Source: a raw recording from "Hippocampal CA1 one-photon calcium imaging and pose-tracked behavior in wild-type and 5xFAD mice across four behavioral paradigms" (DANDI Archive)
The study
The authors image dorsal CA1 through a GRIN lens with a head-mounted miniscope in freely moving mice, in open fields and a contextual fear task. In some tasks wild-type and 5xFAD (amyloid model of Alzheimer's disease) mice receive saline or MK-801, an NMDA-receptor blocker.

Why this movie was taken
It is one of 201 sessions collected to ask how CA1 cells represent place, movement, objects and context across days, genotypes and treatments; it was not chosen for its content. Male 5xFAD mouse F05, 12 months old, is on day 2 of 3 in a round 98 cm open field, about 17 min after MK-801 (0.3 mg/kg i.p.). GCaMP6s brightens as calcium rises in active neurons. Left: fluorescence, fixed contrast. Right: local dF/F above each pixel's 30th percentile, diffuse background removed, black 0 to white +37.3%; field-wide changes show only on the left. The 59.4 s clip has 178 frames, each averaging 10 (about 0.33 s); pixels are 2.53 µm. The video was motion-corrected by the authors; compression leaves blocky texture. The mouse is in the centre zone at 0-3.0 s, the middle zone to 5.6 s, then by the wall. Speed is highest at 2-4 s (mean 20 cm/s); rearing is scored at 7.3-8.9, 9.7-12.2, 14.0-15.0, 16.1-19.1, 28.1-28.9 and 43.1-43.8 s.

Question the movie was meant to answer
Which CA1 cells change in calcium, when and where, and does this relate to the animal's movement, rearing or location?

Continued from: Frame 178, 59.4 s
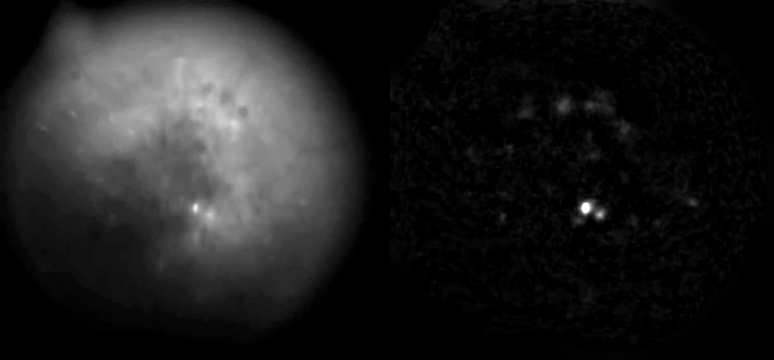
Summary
CA1 pyramidal cells turn excitatory input into sparse firing limited by inhibition, and GCaMP6s reports each bout as a fast calcium rise and slower decay. About a dozen spots are active at 0.0 s. As the mouse runs outward, a new set lights by 2.0-2.7 s and tissue-wide fluorescence rises about 11% by 4.0 s; a tight three-cell cluster then dominates until 9.7 s. At the wall, small groups take turns, with quiet spells near 32 and 37 s and broader recruitment at 38-39 and 45-46 s. From 44.3 s one compact cell dominates, with fresh rises at 49.0-49.4, 53.4-54.4 and 58.4-58.8 s; a neighbour joins only the third bout.

Recruitment repeats. The late cell is the intense cell of the early cluster. One central-column cell fires at 14-15, 22 and 34 s, a separate one leads at 44.0 s, and the 31.2 s leader first lit at 18.5 s.

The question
Partly. The movie shows clearly which cells change and when, but relates this only weakly to behaviour. New cells start during fast running (2.0-2.7 s), yet one fires harder at 4.4 s as speed falls. Tissue-wide fluorescence tends to be higher when the mouse is faster (rank correlation 0.41 over 2 s bins), with one run contributing much of the speed range. Rearing is neither required nor a consistent trigger: 12 of 44 onsets at the wall fall in rears against about 8 expected by time-shifting, which chance could produce. Strong bouts occur without rearing at 21.5-23.5, 34, 49.4, 54.4 and 58.8 s. Location remains open because the mouse stays by the wall from 5.6 s and its position along the wall is not given. One minute in one treated 5xFAD mouse cannot show an effect of genotype or MK-801.

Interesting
1. One cell fires in the centre zone (2.4 s), the middle zone (4.4 s) and then four times by the wall, about 5 s apart, while the mouse hardly moves. I am confident it is one site, unsure of the cause. A single small place field fits poorly; staying in a firing location, internal sequences or high excitability could do it. Single cells also re-fire every few seconds in a nearly still saline-treated wild-type mouse from the same dataset, so this is not a sign of amyloid or MK-801. Test with cell extraction and rate maps over the session, across treatments and genotypes.

2. Immediate neighbours join or replace one another (6.7, 18.1-18.5, 38.9-44.0, 54.4 s), yet one can also fire alone (58.4 s). They could share input or local inhibition. Confidence is moderate, because scattered light mixes signals. Test whether correlation falls with distance after demixing, against time-shuffled data, or with two-photon imaging.

3. Tissue-wide fluorescence rises in several episodes, with the run (4.0 s), in the long rear (18.1 s), and at 37-40 and 45 s. Common input or arousal could cause this, as could blood volume or focus; swings of 13-21% also occur in two nearly still saline-treated wild-type mice. Confidence is low. Test with simultaneous LFP and a calcium-independent reference channel.

